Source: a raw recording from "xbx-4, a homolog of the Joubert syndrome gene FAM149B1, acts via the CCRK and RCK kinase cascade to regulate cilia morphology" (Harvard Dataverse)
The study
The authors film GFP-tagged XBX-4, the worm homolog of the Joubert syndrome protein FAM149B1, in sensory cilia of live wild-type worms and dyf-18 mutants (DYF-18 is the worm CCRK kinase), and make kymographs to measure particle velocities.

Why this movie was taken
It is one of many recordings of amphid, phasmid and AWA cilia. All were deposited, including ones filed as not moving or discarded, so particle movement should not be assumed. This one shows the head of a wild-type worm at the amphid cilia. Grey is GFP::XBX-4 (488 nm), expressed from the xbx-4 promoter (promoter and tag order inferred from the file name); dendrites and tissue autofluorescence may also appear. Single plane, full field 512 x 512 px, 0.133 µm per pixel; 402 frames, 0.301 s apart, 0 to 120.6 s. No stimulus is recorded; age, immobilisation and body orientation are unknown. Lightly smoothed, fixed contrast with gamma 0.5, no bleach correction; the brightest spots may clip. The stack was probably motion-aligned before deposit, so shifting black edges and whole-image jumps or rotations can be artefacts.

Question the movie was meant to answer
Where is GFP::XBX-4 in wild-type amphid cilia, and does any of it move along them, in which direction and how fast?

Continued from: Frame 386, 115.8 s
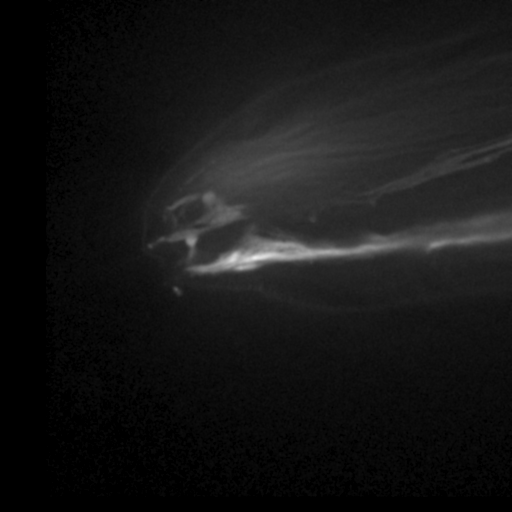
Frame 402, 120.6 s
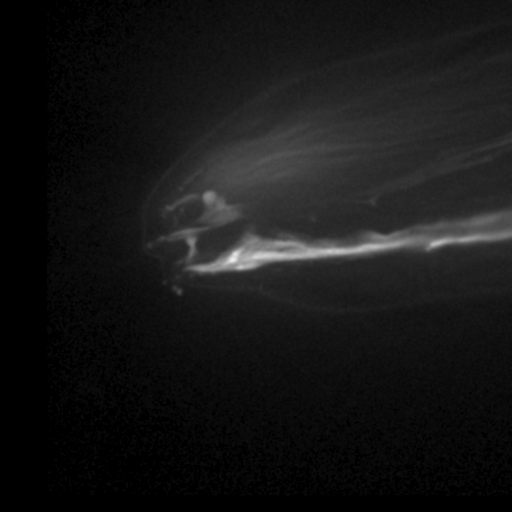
The head shifts to another depth within 0.9 s of 115.8 s, and the amphid neurons then hold most XBX-4 steady to the end. Much as after 48.1 s, the dendritic strand sharpens along its visible length while the opposite strand and the hook dim in place. The spindle's front resolves into bright slanting bundles, the rounded accumulation regains its edge, and extra puncta appear by the nose. So many simultaneous changes fit a small roll, twitch or refocus, not XBX-4 delivery. The strand regains much of its brightness, so defocus had dimmed it, but the spindle recovers little and ends about a quarter dimmer than at 49.9 s, as photobleaching would leave it.

Movement in the tapered front of the spindle stays biased toward the ciliary tips over the remaining 4 s, though no single particle can be timed in so short a run. No bright patch advances, and the streak's abrupt end has stayed put for about 71 s. The amphid thus keeps most visible XBX-4 in a standing pool spanning dendrites and the ciliary region, with a small fraction carried outward along the probable cilia.

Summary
Amphid neurons make proteins in their cell bodies and send them along dendrites to cilia at the nose. In channel cilia, kinesin-2 carries IFT trains outward and dynein returns them. In this wild-type head, GFP::XBX-4 fills a probable dendrite bundle and a brighter spindle about 17 µm long. Its tapered front, some 7 µm, carries particles toward the nose and is probably the cilia; the rest is probably ciliary bases and dendritic endings. Weaker processes and puncta lie nearer the nose tip.

From 0 to 48.1 s the pool kept its arrangement, apart from slow tilt or focal drift by 34.9 s. Just after 48.1 s another depth came into view, mostly within 0.3 s and fully by 49.9 s: the dendritic strand brightened along its length and slanting bundles stood out in the spindle's front. That pattern held, softened by 105.0 s, and sharpened again within 0.9 s of 115.8 s. The head probably rolled, twitched or was refocused. The smaller shared jumps, as at 12.6, 19.5, 62.6, 74.9 and 105.3 s, are stack alignment. At matched depth the spindle dimmed by about a quarter from 49.9 to 120.6 s, as expected from photobleaching.

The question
The movie largely answers this. XBX-4 lies in probable dendrites and the amphid ciliary region, mostly as a standing pool, but individual cilia cannot be told apart. A small fraction moves along the tapered front of the spindle toward the ciliary tips. About a dozen particles could be timed, among them those near 7.5, 26, 38, 62, 82, 93 and 107 s, with a median speed of about 0.55 µm/s (middle half 0.49 to 0.61). They are slower toward the base, about 0.4 µm/s, and often faster toward the tip, about 0.6. This is below the 0.75 to 0.8 µm/s of worm IFT in middle segments and near the 0.5 µm/s of kinesin-II alone [PMC3112216]; cilia tilted out of the plane would also look slow. Return movement, near 20 s and perhaps 102 to 104 s, is doubtful. No comparable tip-directed traffic appears along the rear of the spindle or the dendrite, although the brightest parts are clipped early on. A co-imaged IFT protein would show whether XBX-4 rides ordinary trains.

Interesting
1. XBX-4 is abundant behind the cilia, along more than 20 µm of probable dendrite. It could be a reserve for cilia or act in dendrites, though overexpression could also fill them. I am confident of the signal but less so of its meaning. Endogenous tagging with transition-zone and dendrite markers, plus FRAP, would test this.

2. A rounded accumulation sits among the neighbouring endings, sharp at 53.8 s and softer at 19.5 s. It could be a ciliary-base swelling, a dendritic swelling or GFP aggregate. I am confident it persists, but not of its identity. A z-stack with basal-body, membrane and cell-specific markers would identify it.

3. The streak behind the spindle has an abrupt front end that stayed within a few tenths of a micron throughout the movie, across both changes of depth. A process slanting out of focus should have shifted its end, so a fixed boundary or enrichment is now somewhat more likely. My confidence is low to moderate. A z-stack with a membrane marker would separate them, and FRAP would then show whether XBX-4 exchanges there.

